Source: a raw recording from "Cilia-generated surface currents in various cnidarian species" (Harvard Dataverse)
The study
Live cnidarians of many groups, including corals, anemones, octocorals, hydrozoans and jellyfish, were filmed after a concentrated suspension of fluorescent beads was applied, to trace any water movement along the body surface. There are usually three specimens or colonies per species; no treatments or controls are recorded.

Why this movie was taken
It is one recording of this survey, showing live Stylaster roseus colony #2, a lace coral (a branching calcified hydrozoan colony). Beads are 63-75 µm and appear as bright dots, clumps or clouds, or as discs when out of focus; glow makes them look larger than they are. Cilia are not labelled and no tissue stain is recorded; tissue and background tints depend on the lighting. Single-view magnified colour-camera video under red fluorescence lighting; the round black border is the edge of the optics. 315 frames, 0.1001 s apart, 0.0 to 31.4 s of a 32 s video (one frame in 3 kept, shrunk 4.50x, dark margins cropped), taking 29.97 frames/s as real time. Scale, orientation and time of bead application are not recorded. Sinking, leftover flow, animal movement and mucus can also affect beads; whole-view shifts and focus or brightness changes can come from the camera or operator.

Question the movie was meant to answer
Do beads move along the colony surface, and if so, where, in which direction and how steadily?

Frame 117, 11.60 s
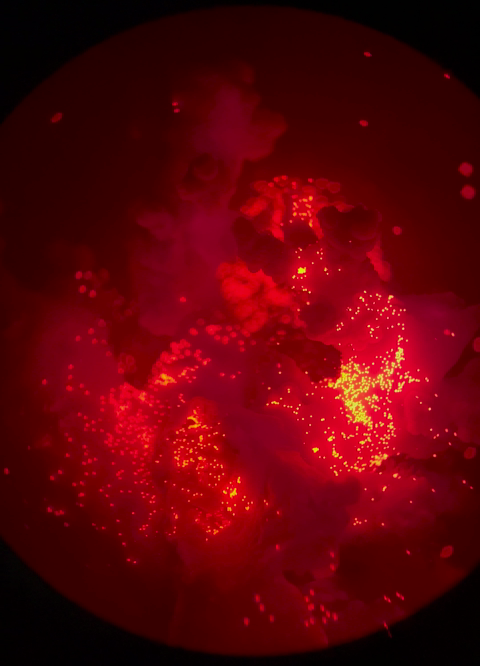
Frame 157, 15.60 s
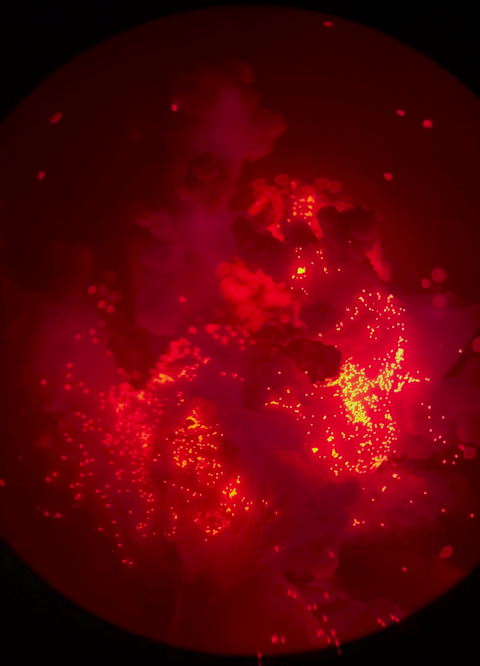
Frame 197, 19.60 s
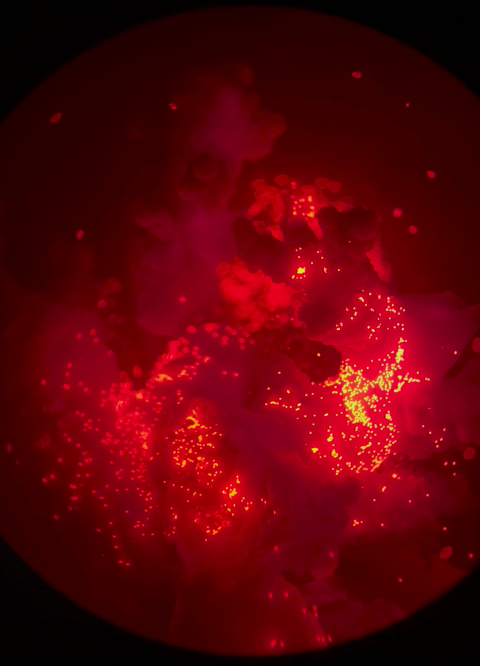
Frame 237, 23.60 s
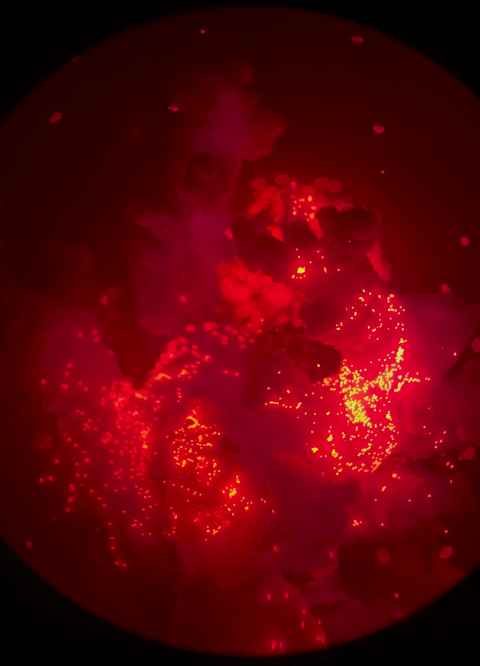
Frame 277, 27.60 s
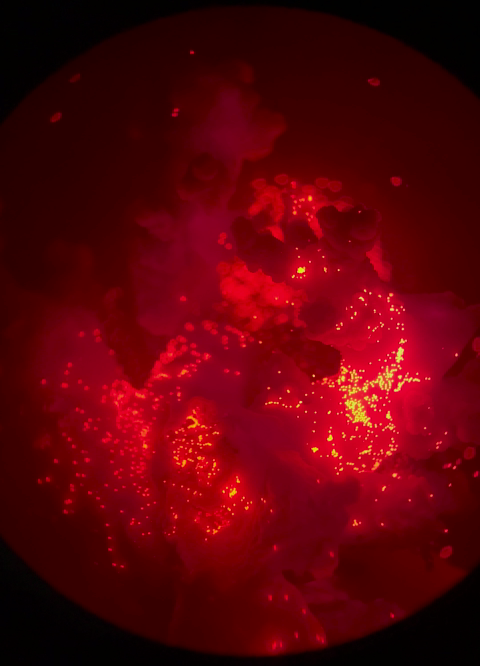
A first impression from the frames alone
Coral surface carries beads in two opposite directions away from one still core. Frames: beads above the core move to the inner rim while beads below it move to the outer rim, along nearly straight paths for about 20 s. The core, the base deposit and the few beads on the ledge below stay put. Neither camera drift nor one bulk current can give opposite directions around a fixed zone. Inference: the coenosarc may have a divide in ciliary or mucus-transport polarity, which would work as a cleaning surface. A convex knob shedding beads downslope would look similar. The background gives no surface transport map for this hydrozoan, so the pattern is worth mapping.

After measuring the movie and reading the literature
Beads creep apart off a lace-coral knob
In one of three recordings of living lace coral, tiny beads crept slowly off two sides of a knob while a clump between them stayed almost still; sliding downhill is the likeliest reason, but no recording tests it.

The tests that would name the cause cannot be run here: no colony was tilted, inverted, stripped to skeleton or had its cilia stopped, and surface height is not recorded. What follows separates what is seen from what is inferred.

Seen: on one knob of one lace-coral colony, beads leave on two sides of a nearly still clump. Measured against beads elsewhere on the colony, 22 of 28 beads above the clump move, 17 of them towards the inner rim; 40 of 41 below it move, 38 of them towards the outer rim; 24 of 29 clump tracks stay under 0.1 px/s. The directions hold in both halves of the recording and in every-third-frame data.

The first reader overstated the pattern. The two main streams are 114 degrees apart, beads on two other sides move inward, some ledge beads move, and the clump itself was less still early on. The field is a saddle, stronger than chance.

It does not repeat in that form: 0 of 2 other colonies show two-way outflow from a still pile. Slow, locally aligned creep does appear in both.

Inferred: a slope is the simplest cause, about 70%. The beads are slightly heavier than seawater and were released above submerged specimens under a stereomicroscope. Both streams end at lips beside dark gaps; the inner gap lies at another depth, and beads bunch, redden and vanish at the lips. Both flanks empty and motion slows. Because the view is a projection, a downhill path would look like sideways transport.

Several measurements do not help that reading. Bead blur and contrast gave no consistent descent. Touching beads above the clump move slower than single ones, though not below it. Tracks seldom stall. Leftover water flow, about 15%, would also explain the slowing. Ciliary or mucus transport, about 12%, would explain the straight aligned tracks, but not readily the slowing or the inflow.

The nearest paper, the source study PMC13111671, states that hydrozoans universally lack surface currents. In the passages I read it lists Stylaster only in Methods and does not mention this creep. Its opposed 'stellar' currents occur in other cnidarians. What is left is a small measurement: beads on living Stylaster do creep in locally aligned patches, so aligned tracks on a rugged colony are not enough to claim transport by cilia.

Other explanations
1. Leftover pipette or ambient flow steered by relief (about 15%). For: pipette in view at frame 1, general slowing including the core, drifting free beads. Against: directions over 110 deg apart within about 100 px and persistent in both halves; in colony 3 the few tracked free beads go down-right while most surface beads go up-left (by eye).
2. Patterned ciliary or mucus transport (about 12%). For: straight, aligned, rarely stalling tracks, bead strings at the rims, creep in all three movies. Against: slowing, inflow on two sides, loss at lips, and the paper's statement that Hydrozoa lack surface currents. No Stylaster cilia staining appears in the text read, so it is not excluded.
3. Camera, focus, tissue motion or processing (about 3%). Against: independent reference, persistence in every-third-frame data, settled focus after about frame 85.

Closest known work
PMC13111671 (opened, nearest): same dataset and species. Same: opposing bead directions on one surface, in its 'stellar' coral currents. Different: those are in other cnidarians and attributed to cilia, while Hydrozoa are reported without currents. Left as new: only the measurement of slow, locally aligned creep in three Stylaster movies, and a saddle pattern in one; its cause is untested.
PMC13319206 (opened, word search only): ciliary flow in black corals; no relevant divergence, gravity or Stylaster passage found.
PMC3142106 (opened, word search only): stylasterid review; sediment sensitivity mentioned, no cilia or mucus passage found.
PMC7200650 (not opened; search abstract only): ciliary vortices in Porites.

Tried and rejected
- Camera drift: rejected with an independent bead reference.
- Frame sampling: every-third-frame tracks give the same directions. Processing: this is a single view shrunk 4.5x with one frame in 3 kept; no averaging was used. Shrinking merges touching beads and may miscount the dense core, and projection hides height, so a real downhill path looks like sideways transport. Projection cannot create the opposed motion but can create its misreading.
- Outflow on all sides: rejected, it is a saddle.
- Repeat of outflow from a still pile: not found, 0 of 2. The colony 3 piles were picked by eye and their rings overlap.
- Depth from bead width, contrast or regional sharpness: inconclusive.
- Clump versus single beads: mixed and confounded.
- Correcting colony 3 by the median of all tracks removed real motion, so tissue registration was used.
- Searches for stylasterid cilia or gravity shedding found no direct test.

